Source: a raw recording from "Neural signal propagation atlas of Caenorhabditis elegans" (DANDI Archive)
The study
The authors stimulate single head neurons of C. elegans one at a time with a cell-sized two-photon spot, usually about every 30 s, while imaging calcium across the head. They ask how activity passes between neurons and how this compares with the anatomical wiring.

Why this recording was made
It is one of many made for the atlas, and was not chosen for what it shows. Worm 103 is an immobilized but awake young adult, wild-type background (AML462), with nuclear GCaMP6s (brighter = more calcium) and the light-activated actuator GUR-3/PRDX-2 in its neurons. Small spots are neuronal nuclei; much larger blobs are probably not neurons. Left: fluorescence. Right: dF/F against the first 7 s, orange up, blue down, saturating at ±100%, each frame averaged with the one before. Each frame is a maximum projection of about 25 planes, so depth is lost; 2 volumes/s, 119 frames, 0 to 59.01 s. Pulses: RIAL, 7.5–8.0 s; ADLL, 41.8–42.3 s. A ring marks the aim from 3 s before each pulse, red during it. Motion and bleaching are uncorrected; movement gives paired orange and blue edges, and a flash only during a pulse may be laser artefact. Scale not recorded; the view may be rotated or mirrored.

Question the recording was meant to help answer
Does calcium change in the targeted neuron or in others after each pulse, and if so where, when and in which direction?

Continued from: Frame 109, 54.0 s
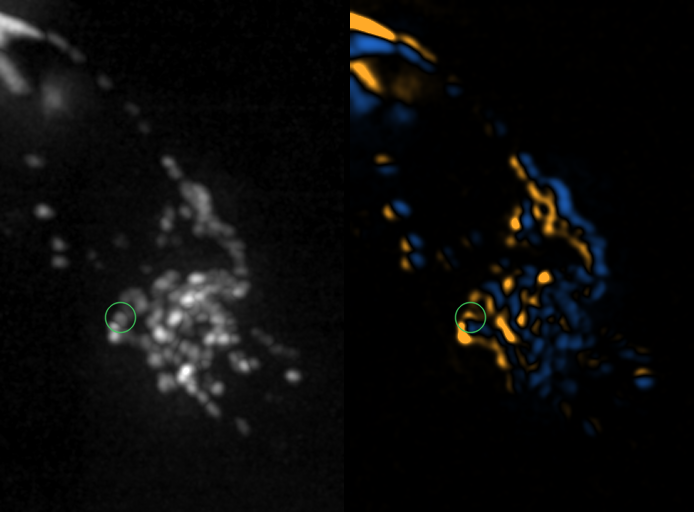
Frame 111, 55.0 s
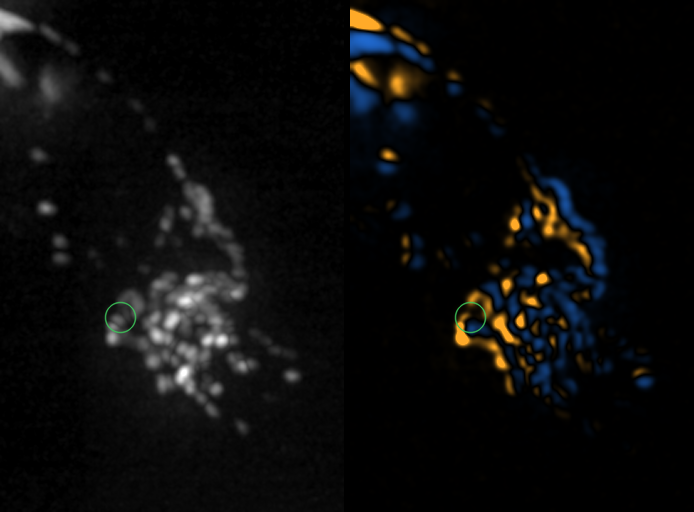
The worm's head is still stretching between the ganglia and the body, probably through continuing changes in body-wall muscle tone. The large blobs and far chain nuclei move farther bodyward, and the outlying nuclei follow, also sliding toward the chain. The ganglionic nuclei move the other way, toward the outlying side, which resembles the stretches at 9.0–9.5 and 33.5 s. Since the 33.5 s stretch had no recent pulse, this one need not involve ADLL.

ADLL's signal is now falling further, to about twice its pre-pulse level. The nucleus is still distinguishable in raw fluorescence as it slides out of the middle of the aim, so both declining calcium and the movement contribute to the weakening arc. There is no renewed rise.

The diffuse dimming of the ganglion breaks up further into small paired edges, and several nuclei look sharper in raw fluorescence. This favours a position or depth change over inhibition or bleaching alone. The nucleus on the chain-facing side stays compact while shifting slightly with its neighbours, so sustained calcium remains likely, but nothing new ties it to ADLL.

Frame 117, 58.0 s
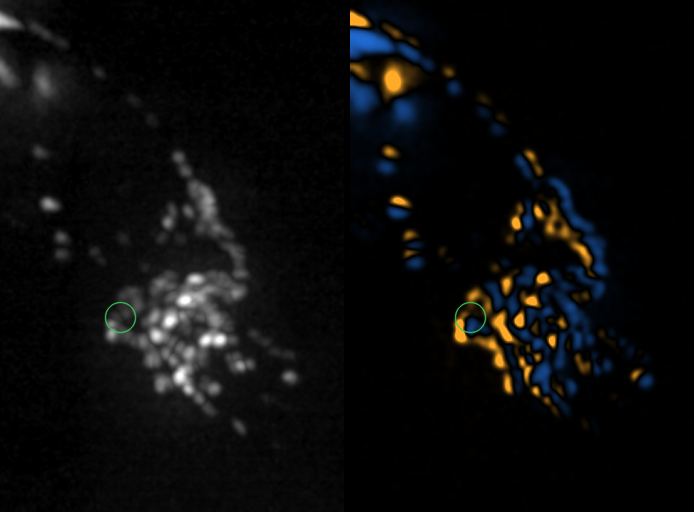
ADLL's transient is ending: by 56–58 s its nucleus is close to its pre-pulse brightness, about 14–16 s after the light. The final drop, at 55.5–56 s, coincides with the fastest movement, so its exact time is uncertain, but the nucleus stays dim once the movement slows, which fits falling calcium. The touching neighbour's signal shrinks slightly.

The worm is still stretching on the body side of the ganglia, and it adds a slight bend, probably through uneven body-wall muscle tone. The outlying nuclei move farther bodyward and toward the chain, fastest until about 56 s. The near chain nuclei continue more gradually through 58.0 s. The strengthened signals on outlying and near chain nuclei are paired edges, so they report this strain, not newly excited neurons.

The nucleus on the chain-facing side keeps a signal well above its baseline, not time-locked to ADLL. Overall, slow responses of both targets are probable: RIAL at about 11–18 s and ADLL at about 44–55 s. Two nuclei in the outlying half of the ganglion are follower candidates for ADLL, but no follower or inhibition is established.

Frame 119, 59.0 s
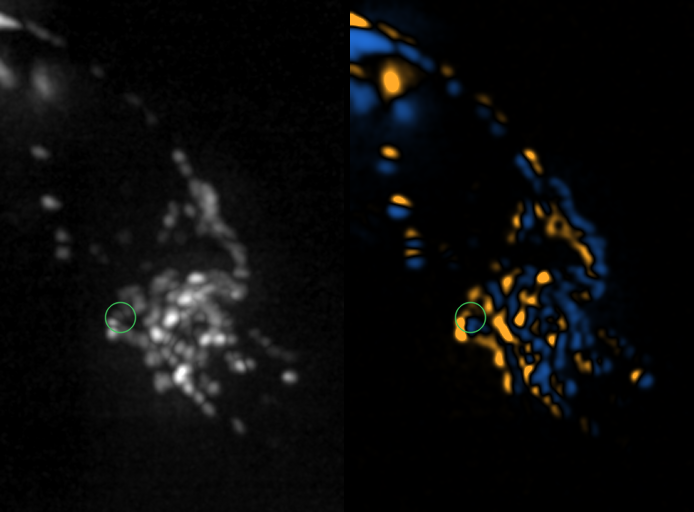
The worm's head changes little in the last second: the outlying nuclei hold their bodyward displacement, so body-wall muscle tone is probably nearly steady. Brightening and dimming along the near chain weaken slightly as some of that tissue eases back.

ADLL ends near its pre-pulse brightness, its response apparently over, with its bright touching neighbour still in place. The nucleus on the chain-facing side stays compact and nearly twice its baseline. A bright nucleus just deeper in the ganglion fades slightly; a change lasting one or two volumes is within ordinary flicker, and 17 s after the pulse it is not evidence that ADLL inhibits it.

The recording therefore ends with both targeted neurons probably having shown slow, transient calcium rises that began after the light, and with two follower candidates for ADLL that single rises cannot confirm. No inhibition is established. Weak responses could still be hidden by the movement, so their absence is not shown.

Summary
Head neurons of C. elegans exchange signals in the nerve ring. Depolarization through GUR-3/PRDX-2 should let calcium into the targeted cell, and nuclear GCaMP6s reports this slowly. The RIAL nucleus flashed to about twice baseline during its pulse, fell back by 9.5 s as the head began to stretch, then rose again to about 1.4–1.5 times baseline from 11 to 18 s and returned by about 19–20 s. The worm held one posture for most of that second rise. The head relaxed, stretched again from about 31.5 to 36 s without a recent pulse, shortened to near its starting posture by 48–50 s, and stretched again until the end, probably through changing body-wall muscle tone. ADLL showed no flash at 42.0 s, but its nucleus became about three times brighter at 44.5 s, stayed so to about 49 s, and faded to near its earlier level by 56 s. A nucleus on the ganglion's chain-facing side and one beside the near chain rose together from about 10–15 s to twice baseline by 25–30 s and stayed high for long after.

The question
Calcium probably rose in both targeted neurons, slowly and after the light. RIAL's flash at 7.5–8.0 s may be largely laser light: in another worm of this dataset a similar flash vanished in the next volume and a slow rise followed. Its later rise, at 11–18 s, stayed with the nucleus and did not recur in later deformed postures. ADLL's rise, 44.5 to about 55 s, filled the nucleus and stood out when the head was close to its starting posture, where the same nucleus had been dim; the abrupt onset coincided with a small movement, so its timing is less sure. Two nuclei in the outlying half of the ganglion brightened around ADLL's response, to about 1.5 and 1.9 times their starting levels. One began before the pulse, so both are only candidates. The chain-facing and chain-side nuclei rose after RIAL's pulse but far outlasted it, and may be spontaneous. A central nucleus dimmed after RIAL's pulse, but it had been ramping up before it and ramped again at 35–40 s, so this is not established inhibition. Weak responses could be hidden, so their absence is not shown. Motion-corrected 3D traces over repeated pulses are needed.

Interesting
1. The chain-facing nucleus and the one beside the near chain climb together over about 15 s and stay high through changing postures. They may share a long-lasting calcium state, started spontaneously or after RIAL. Confidence in a calcium rise is moderate, in a link to RIAL low. Identify them, and compare many RIAL pulses with no-pulse stretches, using a calcium-insensitive nuclear marker.

2. A central ganglionic nucleus ramps up over 0–7 s, falls to about half its early mean by 20–25 s, recovers to 0.9 by 38–40 s and falls again. Its phases do not match posture, so a slow spontaneous rhythm is plausible. Confidence is low to moderate, because bright neighbours crowd it. Longer unstimulated 3D recordings would test whether it repeats.

3. The head returns to similar deformed postures near 13, 33.5 and 59 s, with strain graded between ganglia and body. This suggests a recurring muscle pattern. The recurrence is fairly sure; its cause is not. Image muscle calcium, and compare strain timing with and without pulses and with muscle silenced.

